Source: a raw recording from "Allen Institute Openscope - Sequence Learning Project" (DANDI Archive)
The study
Head-fixed mice on a running wheel passively watch three 2 s natural movie clips (A, B, C) while four visual cortical areas are imaged at two depths each. Random-order sessions come before and after training on the fixed sequence A-B-C, to ask whether cortical neurons come to predict a learned sequence.

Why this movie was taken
It is one excerpt of many, not chosen for any event, from a random-order session after 3 training sessions, 54 min in. Awake male mouse 686381, 137 days old, Cux2-CreERT2;Camk2a-tTA;Ai93(TITL-GCaMP6f). Two-photon imaging of lateromedial visual cortex (LM), 175 µm deep; GCaMP6f in upper-layer excitatory neurons brightens when a cell fires. Left: fluorescence. Right: dF/F against each pixel's median in this clip, 0% black to +56% white; flickering speckle is noise. 142 frames, about 0.42 s apart (4 raw frames averaged), 0-59.33 s; 1.19 µm per pixel; motion-corrected, smoothed. Onsets (s): C -1.3, B 0.7, C 2.7, grey 4.7 and 6.7, A 8.7-16.8 (five), C 18.8 and 20.8, A 22.8, grey 24.8, A 26.8, grey 28.8, C 30.8, A 32.8-36.8 (three), C 38.8, B 40.8, grey 42.8, B 44.8, A 46.8, B 48.8, C 50.8, grey 52.8, B 54.8-58.8 (three). Running: fastest about 27-33 s and 45-57 s, also at the start; otherwise little or none.

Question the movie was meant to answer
Does fluorescence in this field change over the minute, where and when, and does any change relate to clips, grey screen or running?

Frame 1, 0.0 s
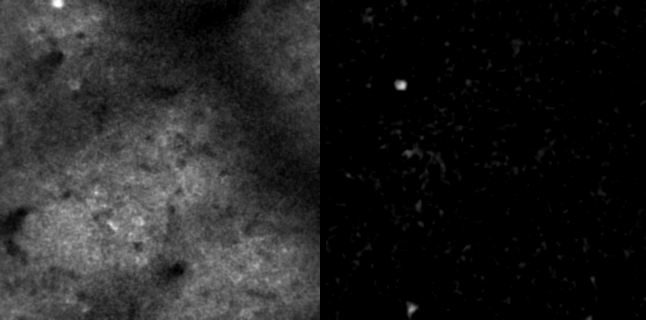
The system is a patch of upper-layer (2/3) excitatory neurons in LM, a higher visual area that receives much of its input from V1. When one of these cells fires, calcium enters through voltage-gated channels and GCaMP6f brightens within tens to hundreds of milliseconds, then fades over roughly a second or less, so each 0.42 s frame reports recent spiking rather than single spikes. Known influences on such cells include the visual image, locomotion and arousal, and local and feedback input. The experiment asks whether training on A-B-C adds prediction; random-order clips and grey screens test that here.

At this moment clip C has been on for 1.3 s and the mouse is running. Activity is sparse: one compact, soma-sized cell is well above its median and matches a small ring-like cell body in the fluorescence, as expected for GCaMP excluded from the nucleus. A second, smaller source is active near the opposite edge. Faint curved threads in the close-up may be dendrites or axons, but are barely above noise. The diffuse glow is mostly neuropil, and the broad dim band and dark patches are probably blood vessels or their shadows. The brightest cell, at the edge, is silent in dF/F, so its brightness reflects a steady signal, not a new response. One frame cannot separate clip from running.

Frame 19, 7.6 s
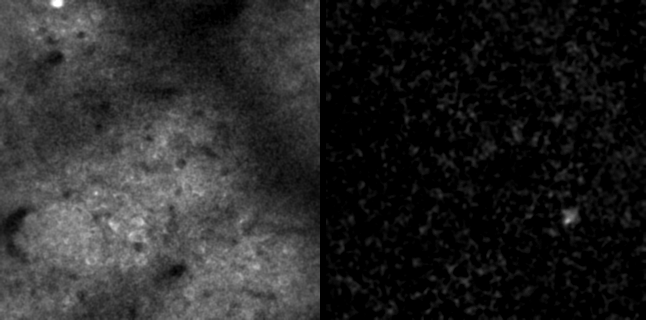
LM passes activity among a few neurons, and clip C recruits them in an order that begins to repeat. As the first C ends, the upper-left and lower-border cells fade and a later group lights: left-central, right-edge, lower-central and lower-border sources. All are near baseline during B, late in which a left-edge soma fires strongly. When C returns, an upper soma leads at 0.2 s, the upper-left and lower-border cells peak together at 0.7 s, more strongly than in the first frame, and the right-edge group follows at 1.5-1.9 s. Each cell is probably tuned to a different stretch of C's imagery, though two presentations are few.

Grey screen does not silence the field. A lower-left neuron, at baseline to C's end, is at the top of the dF/F range 0.3 s into grey and stays high for 1.3 s, outlasting a brief GCaMP6f transient, so it probably fired repeatedly. It fades as a second grey begins and is not re-excited. Weaker cells in the middle and right of the field light during grey. An offset response, spontaneous firing or a learned expectation all remain possible; one instance cannot decide.

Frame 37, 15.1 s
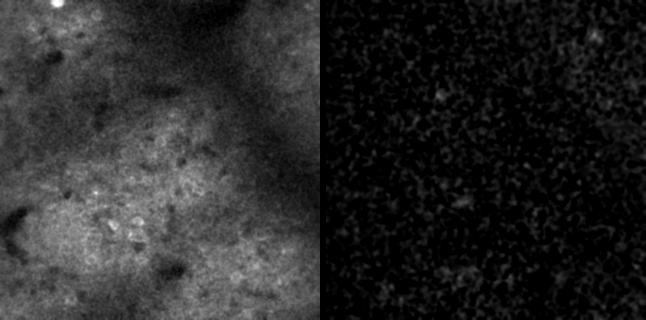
LM's excitatory neurons respond to repeats of clip A with a short sequence that recurs at each showing. A neuron left of mid-field fires late in all three complete showings, 1.8 s into the first, 1.9 s into the second and 1.5 s into the third, and is near baseline in between, so it probably prefers late-A imagery. Earlier in the clip, a lower soma lights at 0.6-0.7 s in all three, joined in the second and third by a mid-field soma and a weak one at right. The first two are rising again as the fourth showing starts.

Other cells are less reliable. A lower-right soma is very bright 0.2 s into the second A but weaker around the start of the third, and two upper-central somata fire 1.5 s into the second with only one, faint, returning. Timing is therefore steadier than gain.

The field is nearly empty about 1.1 s into both the second and third A, so that lull belongs to the clip rather than to adaptation. The weak right-hand cell from grey fades before A begins, so A did not silence it. The mouse is barely running, so locomotion is not needed.

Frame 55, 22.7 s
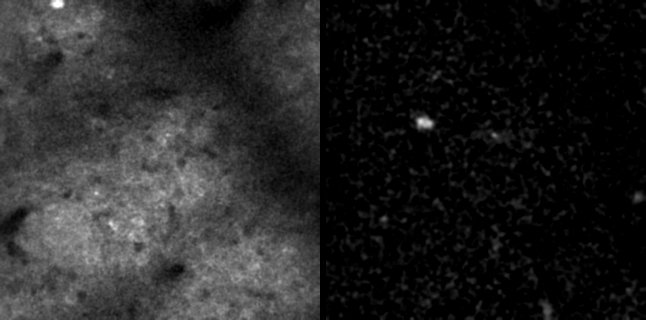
Clip C again drives LM cells in the order seen earlier. First A finishes its own sequence: a lower-border soma fires 0.8-0.9 s into the fourth and fifth showings, and the neuron left of mid-field late in each. As C begins, an upper and a central soma jump in its first frame, which averages about 0.4 s and so can hold a visual response. The upper-left and lower-border somata then reach the top of the dF/F range at 0.6 s, and the right-edge group lights from 1.4 s. The mouse is near rest, so early C responses do not need running.

C repeated at once drives the early cells much less: the upper soma reaches about half its previous peak, the central a third, the upper-left a fifth and the lower-border a tenth. Late-C cells return as strongly or more, at 1.5-1.9 s. Adaptation could explain this, as could an eye movement or blink that changed the image.

The lower-left neuron that answered grey fires 1.0 s into the first C and again in the first second of the next, with no grey screen present. It is therefore not purely a grey detector, and may respond when local image content is lost.

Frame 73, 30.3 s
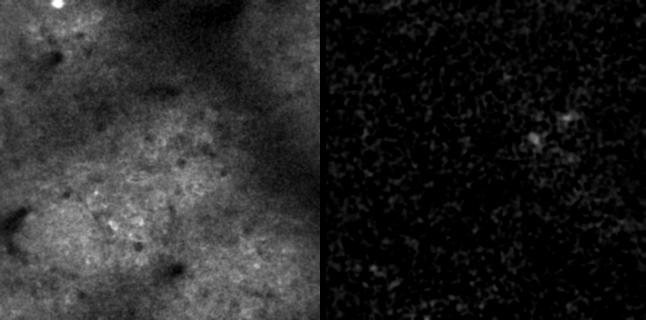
LM's lower-left neuron fires at two more changes from clip to grey, making a clear link. It is at baseline late in A, bright 0.4 s into grey, and saturates the dF/F range from 0.9 s to the end of that grey. It is still lit 0.1 s into the next A and falls to near baseline about a second in. At the next grey it is already bright at 0.2 s, having been at baseline in the frame before, so this looks like a fast response to the change rather than firing late in A. This time it is nearly off by 1.5 s, so its duration varies. The first response came before the fast bout, so running is not needed. Its firing during the paired C clips still warns that loss of local image content, rather than grey itself, may be the trigger.

Both A showings bring back A's usual sequence: mid-field and lower-border somata around 0.6-1.0 s, then the neuron left of mid-field at 1.6-1.8 s. The A that follows C drives a mid-field and a lower soma more strongly than any earlier A. Two weaker cells light in late grey, with no clear field-wide rise during running.

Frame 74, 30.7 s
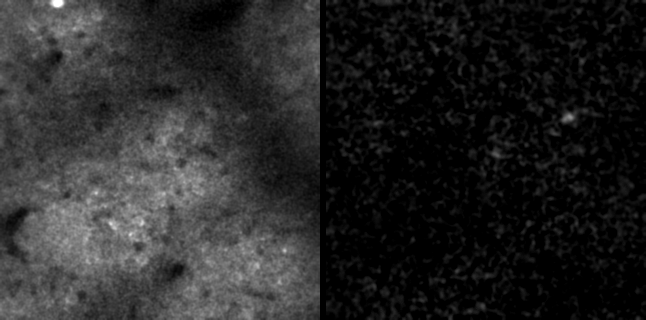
At the end of this grey period, LM is down to a few weakly active neurons, and two that were lit together now part ways. The cell nearer the middle of the field falls into the background within one 0.42 s frame, about as fast as GCaMP6f clears after a few spikes, so it has probably stopped firing. Its upper-right neighbour was similarly bright and barely dims, which suggests it fired again. A fainter patch appears mid-field, soma-sized but barely above the speckle, so it is only a possible third cell.

The lower-left grey-responsive neuron stays dark, strengthening the view that its firing is tied to the change to grey rather than to grey itself. Clip C is only about to start, so it cannot explain the cells already active. Spontaneous firing, running-related drive or expectation all remain possible. The mouse is running fast, yet neither the neuropil nor most cells brighten, so running is not raising fluorescence across this field.

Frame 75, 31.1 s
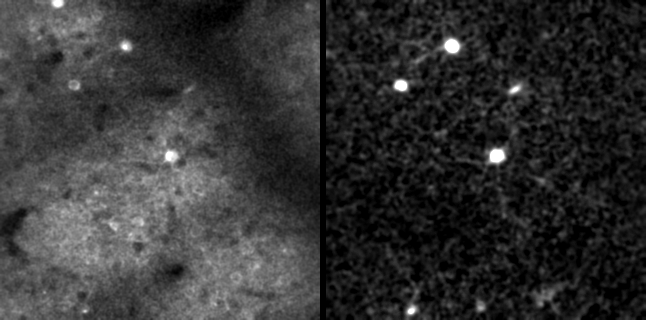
Clip C's onset drives the strongest response so far from LM's early-C cells. About 0.3 s after grey gives way to the clip, three somata, upper, upper-left and central, jump to the top of the dF/F range within one frame, with an elongated, neurite-like source and a small one at the lower border. These are the cells that lit early in C at 18.9-19.4 s. C followed A then and follows grey now, so the clip's opening imagery, not the stimulus before it, is what they share. Visual latency plus GCaMP6f's rise fits the delay. The mouse was near rest for the earlier response, so running is not required, though it may have added gain here.

The central cell matches the doubtful mid-field patch, so that was a real cell beginning to respond, either just before C or in the first moments of it that the previous frame averaged. Faint threads beside it and the upper soma are probably dendrites carrying calcium from back-propagating spikes. The upper-right cell has gone quiet. The background rises even over vessel shadows, so stray screen light fits better than widespread neuropil firing.

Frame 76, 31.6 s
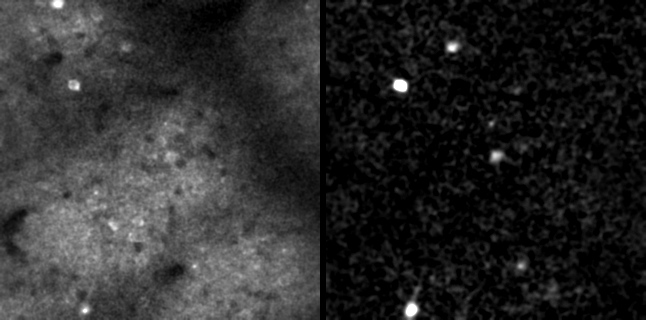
LM's response to clip C moves from its first cells to its second, in the order seen in earlier showings. The upper and central somata fall well below their peaks within one 0.42 s frame, and the elongated neurite-like source almost vanishes, which fits a short volley of spikes that stopped as GCaMP6f cleared calcium. The upper-left soma brightens further in the fluorescence, so it kept firing or started later. The lower-border source also grows brighter and larger, with a thin process attached, probably a dendrite.

The upper-left and lower-border pair likewise followed the upper soma by about one frame in the C showings at 2.7 and 18.8 s. A repeated lag favours preference for different moments of the clip over chance, adaptation or local inhibition alone. The threads beside the upper and central somata fade with them, supporting spike-linked dendritic calcium. The background rise has shrunk while the mouse still runs fast, over vessel shadows as well as tissue, so it is neither sustained running drive nor clearly neuropil. A weak soma appears in the lower field.

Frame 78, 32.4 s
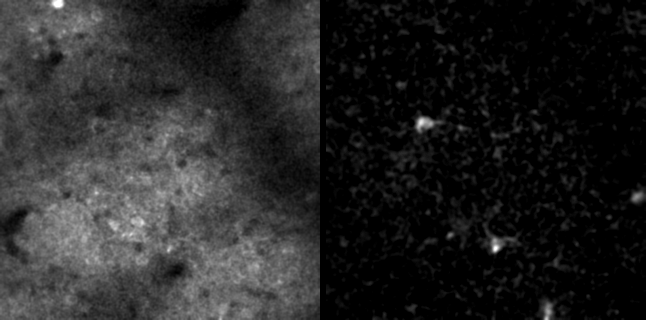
LM replaces its early-C group with its late-C group before the clip ends. The upper-left soma and lower-border source, which had outlasted the onset burst, fall sharply 1.2 s into C along with the other early cells, and only a trace remains at 1.6 s. Their firing has probably stopped, leaving GCaMP6f to clear.

A left-central soma, a lower-central cell and sources at the right edge and the lower border then brighten in one step at 1.6 s. These are the cells that lit together near the end of earlier C showings (0.4 and 22.3 s). The left-central soma has a crescent shape with a thin process, and the lower-central cell has branching processes, so spikes probably carried calcium into their dendrites.

A handover at the same point of C, near rest and during running alike, fits tuning to different moments of the clip. Anticipation of its end would be hard to separate from this, but the next stimulus varied between showings, so nothing here requires it. Fast running does not explain the lull between the two groups.

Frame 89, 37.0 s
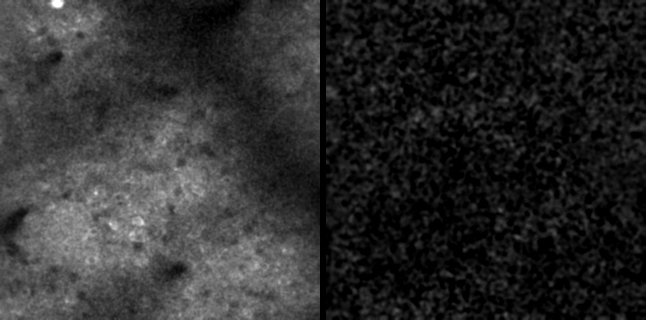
LM runs through clip A's sequence twice more, with the cells that served earlier A showings. A mid-field soma is bright 0.4 s into A, with an adjoining source beside it, and fires again 0.5 s into the next. A lower-border soma follows at 0.9-1.0 s, an upper-central and a lower one at 1.3-1.4 s, and the neuron left of mid-field at 1.7-1.8 s. Input carrying the clip's changing features could trigger each cell when its preferred content recurs. In V1 too, neurons answer natural movies in brief episodes fixed in time while their gain varies (PMC8397750).

Reliability is partial: the strongest cell at 1.3 s, an upper-central soma, does not come back in the second showing. It also fired at the C-to-A change, so A may not be its main drive. Running has largely stopped, so these responses do not need it.

At 0.2 s into the third A, no soma stands out. The faint rise extends over the vessel shadows too, so it is probably an imaging offset, not widespread firing.

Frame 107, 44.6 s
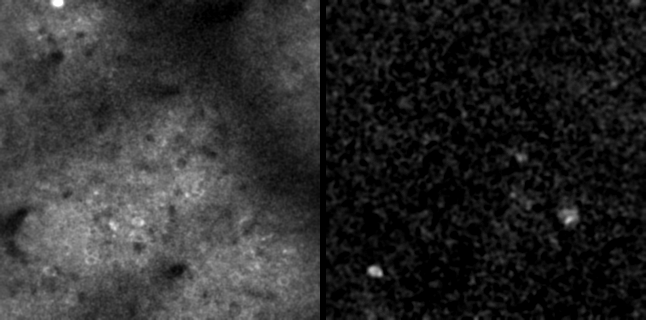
LM's lower-left neuron responds to the change to grey again, now after clip B, as earlier after C and A, so the change fits better than any one clip's ending. It is absent late in B, just visible 0.1 s into grey, strong at 0.5 s, nearly faded by 1.4 s and lit again at 1.8 s, so it probably fired at least twice, with the mouse barely running. Loss of contrast, release from clip-driven inhibition or a learned signal could drive it. A right-hand soma and a mid-field one, both active in the first grey pair, also brighten from about 1 s.

Clip C repeats its order near rest: upper, central and upper-left somata by 0.3 s, upper-left and lower-border peaking at 0.8 s, and the left-central and right-edge late-C cells at 1.6 s. C followed A here and grey last time, so early-to-mid-C tuning is well supported. A different left-hand soma with a thin process, probably a dendrite, joins at 0.8 s for the first time, so the ensemble is not fixed.

Clip B recruits an upper-left soma at 0.9 s and, late on, the left-edge cell that fired late in the first B, more weakly than then. A's usual cells had fired before C.

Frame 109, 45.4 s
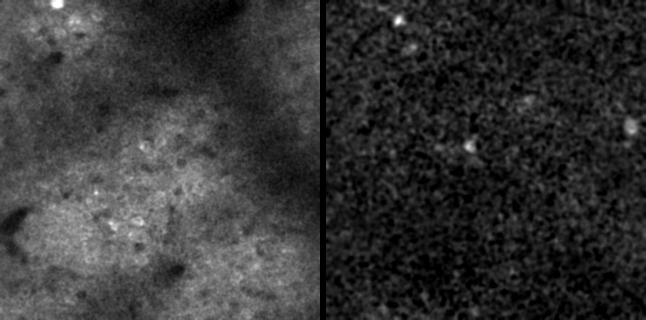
LM hands activity from its grey-period cells to a new group as clip B replaces grey. The lower-left grey-responsive neuron and the right-hand soma are already faint 0.2 s into B and lost in the speckle by 0.6 s. Their decline is too early to credit B with silencing them; they probably stopped firing late in grey, and GCaMP6f then cleared. A small mid-field source, also lit during grey, is still visible at 0.2 s before it too vanishes.

By 0.6 s, upper-left, central and right-edge somata are bright, with weaker sources nearby. The upper-left soma also fired 0.9 s into the last B, near rest, so clip imagery is its likelier drive. Fast running begins about now, so for the central and right-edge cells, barely seen in earlier B showings, this showing cannot separate the two. An elongated source beside the central soma lights first, at 0.2 s, perhaps a neurite of another cell. The background rises over vessel shadows as well as tissue, fitting stray screen light rather than the whole field lighting up.

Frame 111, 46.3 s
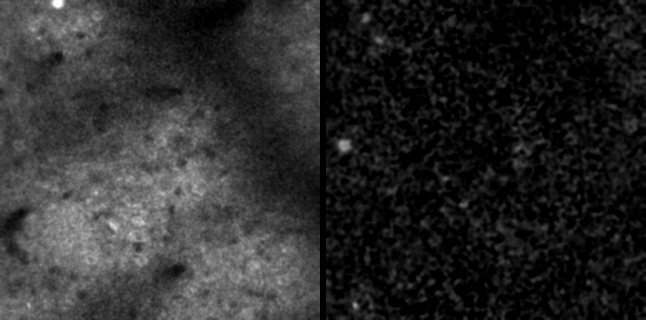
LM replaces its early-B cells with another small group while clip B still plays and the mouse runs. The central soma drops into the speckle within one 0.42 s frame, suggesting a short volley of spikes and then GCaMP6f clearance. The upper-left and right-edge somata fade more slowly, still visible 1.1 s into B and nearly gone at 1.5 s, so they probably fired a little longer. A small lower-right source appears only at 1.1 s, perhaps a neurite or the edge of a cell.

At 1.5 s, a left-edge soma brightens abruptly, with a smaller source in the lower-left corner. The soma is at the site of the cell that fired late in both earlier B showings, one with the mouse running and one near rest. A third response at the same point supports late-B tuning and shows that running is not essential for it, although size varies. The background falls rather than rises during running, over vessels as well as tissue, so running is not brightening the field.

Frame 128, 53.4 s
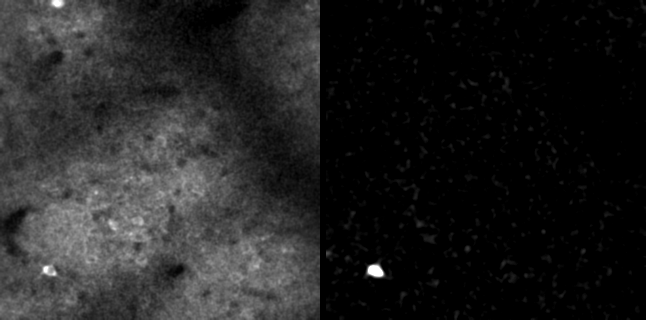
LM runs through all three clips' sequences before its lower-left neuron again answers grey. In A, mid-field, lower-border and upper-right somata fire at 0.7 s and the neuron left of mid-field at 1.6 s. In B, the upper-left and right-edge somata of the last B return at 0.9 s without the central cell. The left-edge soma, which had reached its peak at the end of the last B, saturates at 1.7 s and is only decaying as C starts, so its drive is late in B.

C then gives its fullest sequence: the upper soma at 0.1 s; upper-left, lower-border and neurite-like sources at 0.5 s; left-central and lower-central cells at 1.8 s. These late cells show processes, and a bright central spot with long, thin branches lights with them, probably dendrites filled with calcium.

The lower-left neuron is at baseline through this C, bright 0.2 s into grey and dominant at 0.6 s. It has now fired after all five clip-to-grey changes, after A, B or C and with or without running, but was not re-excited when grey followed grey. Loss of contrast, a luminance step or release from inhibition could drive it. The background dims over vessels too, fitting less screen light rather than quieter neuropil.

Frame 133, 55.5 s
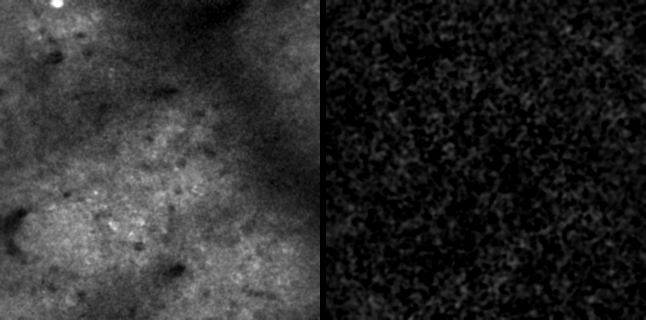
LM's lower-left neuron completes its response to grey and stops before clip B arrives. It stays near the top of the dF/F range 1.1 s into grey, is only faint at 1.5 s and is lost by 1.9 s, so B did not silence it. Firing probably ended around mid-grey and GCaMP6f then cleared. After the last A-to-grey change it was also nearly off by 1.5 s, whereas at the other three earlier changes it was still lit at 1.6-1.8 s, so the response recurs but its duration varies; adaptation or local inhibition could end it.

Clip B then recruits almost nothing. A small mid-field source with a faint halo, perhaps a neurite, appears 0.3 s into B and is gone by 0.7 s; it sits where a source lit near the start of the last two B showings, so it may be tuned to B's opening. The upper-left and right-edge somata, lit at 0.6 and 0.9 s into the last two showings, are absent at 0.7 s despite running, so clip timing does not guarantee a response. The weak speckle rises even over vessel shadows, so an imaging offset or stray screen light fits better than widespread firing.

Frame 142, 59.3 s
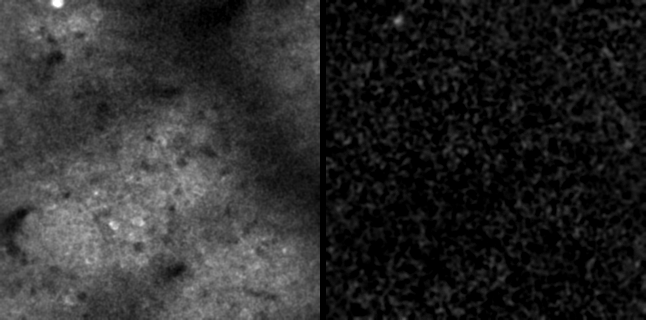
LM's left-edge neuron again fires late in clip B: its soma is bright 1.6 s into this showing and fades as B restarts, then is bright again 1.7 s into the second B, when running has largely stopped. It has now fired late in all six B showings seen to their end, the field's best support for within-clip tuning. It also fired near rest at 42.5 s, so it does not need running, and being dim 0.1 s after B ends is only its decay.

The second B briefly recruits a strong ring-shaped soma near the upper border and a weak mid-field source at 0.4 s, absent from earlier B showings, then a right-central soma at 1.3 s. The upper-left B soma, silent in the first of these three, returns weakly at 0.8 s and again 0.5 s into the third. Its timing therefore holds while its strength varies and sometimes fails.

The lower-left neuron stays dark as B follows B, as expected if it needs a loss of image content. Background rises recur at similar phases of B, even over vessels, favouring stray screen light over field-wide firing.

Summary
LM's upper-layer excitatory neurons fired sparsely, in short sequences that recurred at fixed points of each clip. C recruited upper and central somata at 0.1-0.3 s, upper-left and lower-border ones at 0.5-0.8 s, and left-central, lower-central and right-edge cells at 1.4-1.9 s. The upper-left cell was active in all seven C showings, but weakly at 21.0 s, when C repeated at once. A recruited mid-field and lower somata at 0.4-0.9 s, a lower-border one near 0.8 s, and one left of mid-field late in all eleven showings. A left-edge cell fired late in all six complete B showings, and an upper-left one at 0.5-1.0 s in most. A lower-left neuron fired after all five clip-to-grey changes (from 5.0, 25.2, 29.0, 42.9 and 53.0 s), not when grey followed grey, but also in the C pair (19.8-21.9 s).

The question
Yes. Fluorescence changed throughout, in scattered somata and processes, mainly with clip moment and with clip-to-grey changes. About 51 of 90 active sources followed stimulus and moment better than time-shifted traces; a few would by chance. Timing was steady and gain variable, as in V1 (PMC8397750). Running was neither needed nor clearly effective: the upper-left C response reached 143% and 106% near rest and 140% and 158% during running. Small background rises tied to the clips covered vessels too, fitting stray screen light; no depth shift was found. Single spikes are often missed in this mouse line (PMC8060029). One random-order minute cannot show learned prediction.

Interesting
The lower-left neuron probably signals loss of image content. In this mouse's session before training, the same field holds a cell at the matching place that answered all eight clip-to-grey changes and none of three grey-to-grey ones, so training is not needed. I am confident of the link, less of its cause; varying luminance, contrast and clip endings separately would test it.

Clip tuning also predates training: at matching places, cells preferred the same parts of A, B and C. Learning, if present, would more likely change gain or anticipation than create these sequences. Matching cells across many trials of both sessions would test that.

When C followed C at 20.8 s, early cells fell to a tenth to a half of their previous peaks while late-C cells did not, and the lower-left cell fired. The pair of C clips before training showed no such fall, so simple adaptation is doubtful; an eye movement or blink is my guess, with low confidence. Pupil tracking would decide.

The very bright upper-edge cell stayed steady. It may overexpress GCaMP or be unhealthy; lower laser power and z-stacks would help.

